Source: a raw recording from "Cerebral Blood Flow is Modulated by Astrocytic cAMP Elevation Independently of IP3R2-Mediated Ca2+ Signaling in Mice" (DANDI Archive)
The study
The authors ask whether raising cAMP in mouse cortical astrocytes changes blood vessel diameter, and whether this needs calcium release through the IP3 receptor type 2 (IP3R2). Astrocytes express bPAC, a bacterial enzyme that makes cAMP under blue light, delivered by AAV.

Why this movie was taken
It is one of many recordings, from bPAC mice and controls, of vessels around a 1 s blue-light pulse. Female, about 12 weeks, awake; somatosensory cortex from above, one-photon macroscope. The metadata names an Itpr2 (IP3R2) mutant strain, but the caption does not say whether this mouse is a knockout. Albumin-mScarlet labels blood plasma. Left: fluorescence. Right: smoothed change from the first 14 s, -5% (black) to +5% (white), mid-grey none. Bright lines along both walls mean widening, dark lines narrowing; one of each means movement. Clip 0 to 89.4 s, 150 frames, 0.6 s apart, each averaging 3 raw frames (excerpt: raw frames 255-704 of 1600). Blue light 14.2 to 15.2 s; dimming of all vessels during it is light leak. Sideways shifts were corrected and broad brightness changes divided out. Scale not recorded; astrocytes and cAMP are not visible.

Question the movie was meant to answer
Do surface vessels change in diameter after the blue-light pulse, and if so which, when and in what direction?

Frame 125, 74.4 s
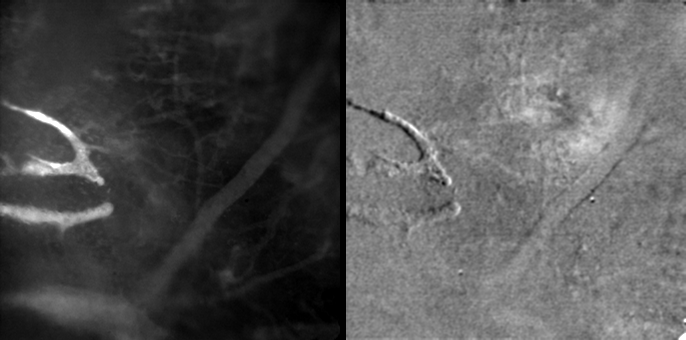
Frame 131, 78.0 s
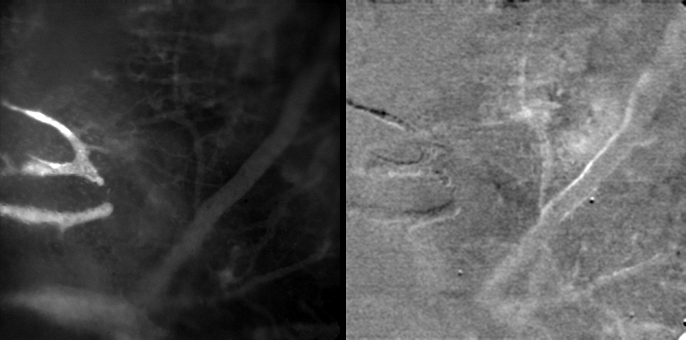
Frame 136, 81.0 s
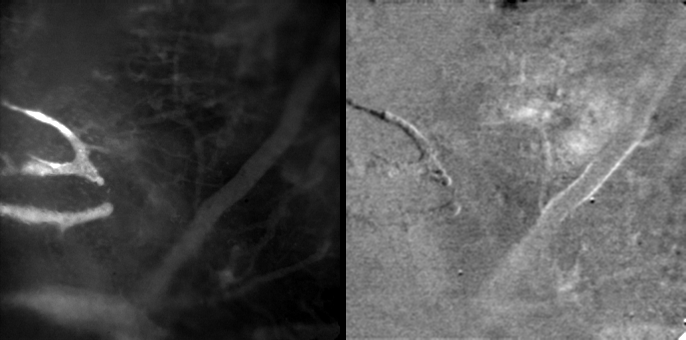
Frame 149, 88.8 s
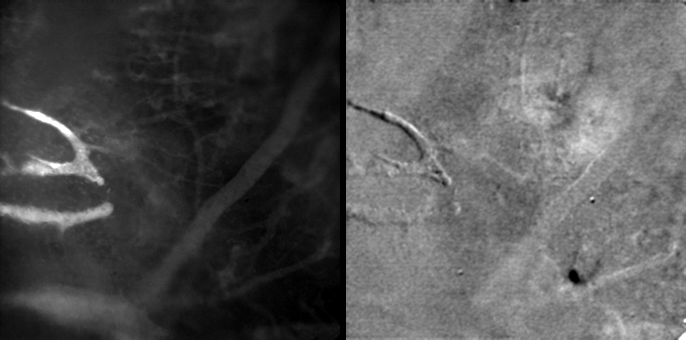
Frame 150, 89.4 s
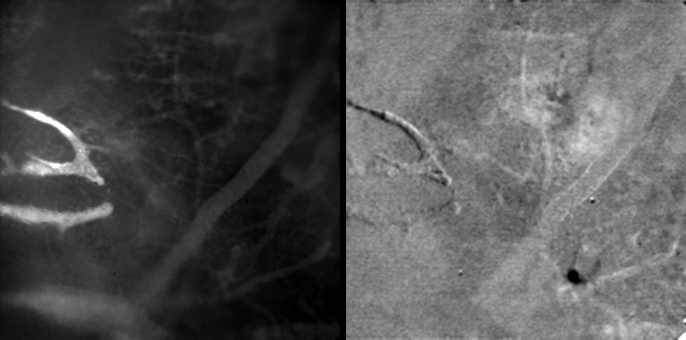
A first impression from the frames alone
A vascular knot suddenly loses plasma signal while its feeding branch stays filled. Frames: from about 84.6 s the knot darkens sharply to about 30% below its early level and is still falling at the end. At 86.4 to 89.4 s thin dark streaks run from it toward the broad vessel, while the neighbouring lower branch is bright. Milder dips came at about 24 s and at 54 to 63 s, and the knot refilled by about 65 s. Known: red cells displace labelled plasma, and small branch points can close or plug. Inference: this may be a branch opening or precapillary segment that intermittently closes or packs with red cells. The last episode follows the largest late arterial dilation by a few seconds. The cause is open, and a very local depth change is still possible.

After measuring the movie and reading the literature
Small vessel junction suddenly loses plasma signal
In one awake mouse, one small junction of vessels at the brain surface lost about half of its plasma glow above background within about six seconds, just after a thin twig joining it dimmed; this was probably a shift in the mix of plasma and red cells, which was not measured, and similar losses in other movies suggest it is ordinary.

The untested part comes first: red cells, flow, flow direction and vessel type are not measured, and the clip ends before the knot refills. What follows is one event at one knot in one movie.

The observation is real. The knot centre loses about 30% of displayed brightness, and the whole knot 5.5% of raw signal or about half of its contrast above background. It passes 3 SD at 84.6 s and falls faster than at any earlier time in the clip, 15.5% against 9% over 3 s. The loss covers the knot and one twig, while three other arms and the lower branch do not dim.

Focus was the main threat. Blur would spread light into the surround. Instead, integrated signal is lost and the surround falls slightly. Neighbours keep their contrast and shifts are small. Averaging three raw frames into 0.6 s could blur order and hide brief flow, but could not create a 6 s local loss. The excerpt hides recovery. Shift correction makes jumps in this movie, near the 24-26 s dip, but not at 82-90 s.

A twig takes part. The lower twig passes threshold before the knot centre in 8 of 8 settings, by 0.6 to 1.2 s. The upper twig does so in only 4 of 8, and its step hardly exceeds its own noise. The knot centre had begun to sag by 82.8 s. So blood of different content entering from the twig is plausible, not shown. The twig's fall is also smaller than the knot's.

The first reader's feeding branch is not shown to feed the knot, and the left streak is an older, slow fade. Nor did the event follow the largest late dilation. Of ten branch peaks, four were followed by knot falls above 5% and six were not, including the largest. Nothing ties the event to blue light or cAMP.

It is probably ordinary. Whole segments lose plasma signal at viewed sites in 3 of 5 other movies, including two other mice. They were not seen in the one control or in 365, where only three sites were viewed. A detector fires in all six movies, but it cannot separate this from wall changes.

The simplest explanation is a shift in the mix of plasma and red cells, or slowed packed blood. Narrowing or a plug remains possible. The nearest paper opened is PMC6750893, on unequal red-cell sharing at cortical branches; stalls of seconds are known in capillaries. What remains new is a wide-field example at a junction. The source paper could not be opened; its record mentions diameters only.

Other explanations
1. Narrowing or closing of a segment (sphincter, branch opening), about 13%. For: loss of integrated signal also fits a shrinking lumen. Against: nothing shows an arteriole side. Lumen width in the knot is not resolved, so this is untested, not refuted.
2. Cell plug or stall, about 6%. For: local and sudden. Against: no labelled cells; a plug alone need not darken plasma.
3. Local tilt or depth change, about 4%. Tested: simulated blur that lowers the peak by 13.5 counts loses 738 within 16 px and brightens the 11-15 px ring by 2.1; the knot lost 2360 and that ring fell 0.35. Neighbour contrast is 1.01-1.06 while knot contrast falls to 0.71; shifts from frame 142 are at most 0.28 px. Not covered: tilt combined with a changed light path.
4. Processing, about 2%. Seen in the left panel; a known jump artefact elsewhere in this movie does not occur at 82-90 s.
5. Driven by the blue light, cAMP or arterial dilation: not shown. Onset is about 68 s after light. After 10 branch peaks the knot fell more than 5% within 9 s in 4 (19.2 s -7.7%, 41.4 s -6.3%, 52.2 s -10.8%, 79.2 s -25.1%) and did not in 6, including the largest (67.2 s, -0.8%). A loose relation is not excluded; no shuffle test was made.

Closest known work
Nearest opened: PMC6750893 (passages). Red cells split unequally at cortical branches, making hematocrit uneven, and red-cell fluctuations drive velocity fluctuations in its model. Same: the mechanism proposed here. Differs: simulation and single-vessel two-photon measurements; no wide-field junction losing plasma signal.
PMC10495839 (passages): capillary stalls, most under 8 s. Same time scale; single capillaries.
PMC12340613 (passages): brief stalls with oxygen falls; capillaries.
PMC6971292 (passages): precapillary sphincters lower flow and hematocrit in branches. Fits the first reader's idea; arteriole side not shown here.
PMC10487464 (passages): same plasma label, thinned skull and macroscope; arteriole diameters.
PMC9606131 (passages): the label; red cells are dark gaps in capillary scans.
PMC7571285: search abstract only, not opened; red-cell redistribution after dilating a microchannel in vitro.
Left as new: one wide-field example at a junction. The mechanism is not new.

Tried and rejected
Focus blur as the cause: rejected by integrated signal and ring. In-plane drift: rejected. Twig-leads claim: kept only for the lower twig, 0.6-1.2 s; my earlier '1-2 s, front running into the knot' was too strong. 'No comparable loss in three movies of other mice' and 'more common in this mouse': withdrawn, because 355 and 356 show whole-segment losses. 'An equal dilation at 67 s had no sequel': the 67 s peak was larger, and 4 of 10 peaks were followed by falls above 5%. Fixed detector as a count of the phenomenon: rejected, it mixes walls and dilation. Left vessel steps near 25-32 and 74 s: artefact of shift correction. The first registration call failed on an option name and was redone.

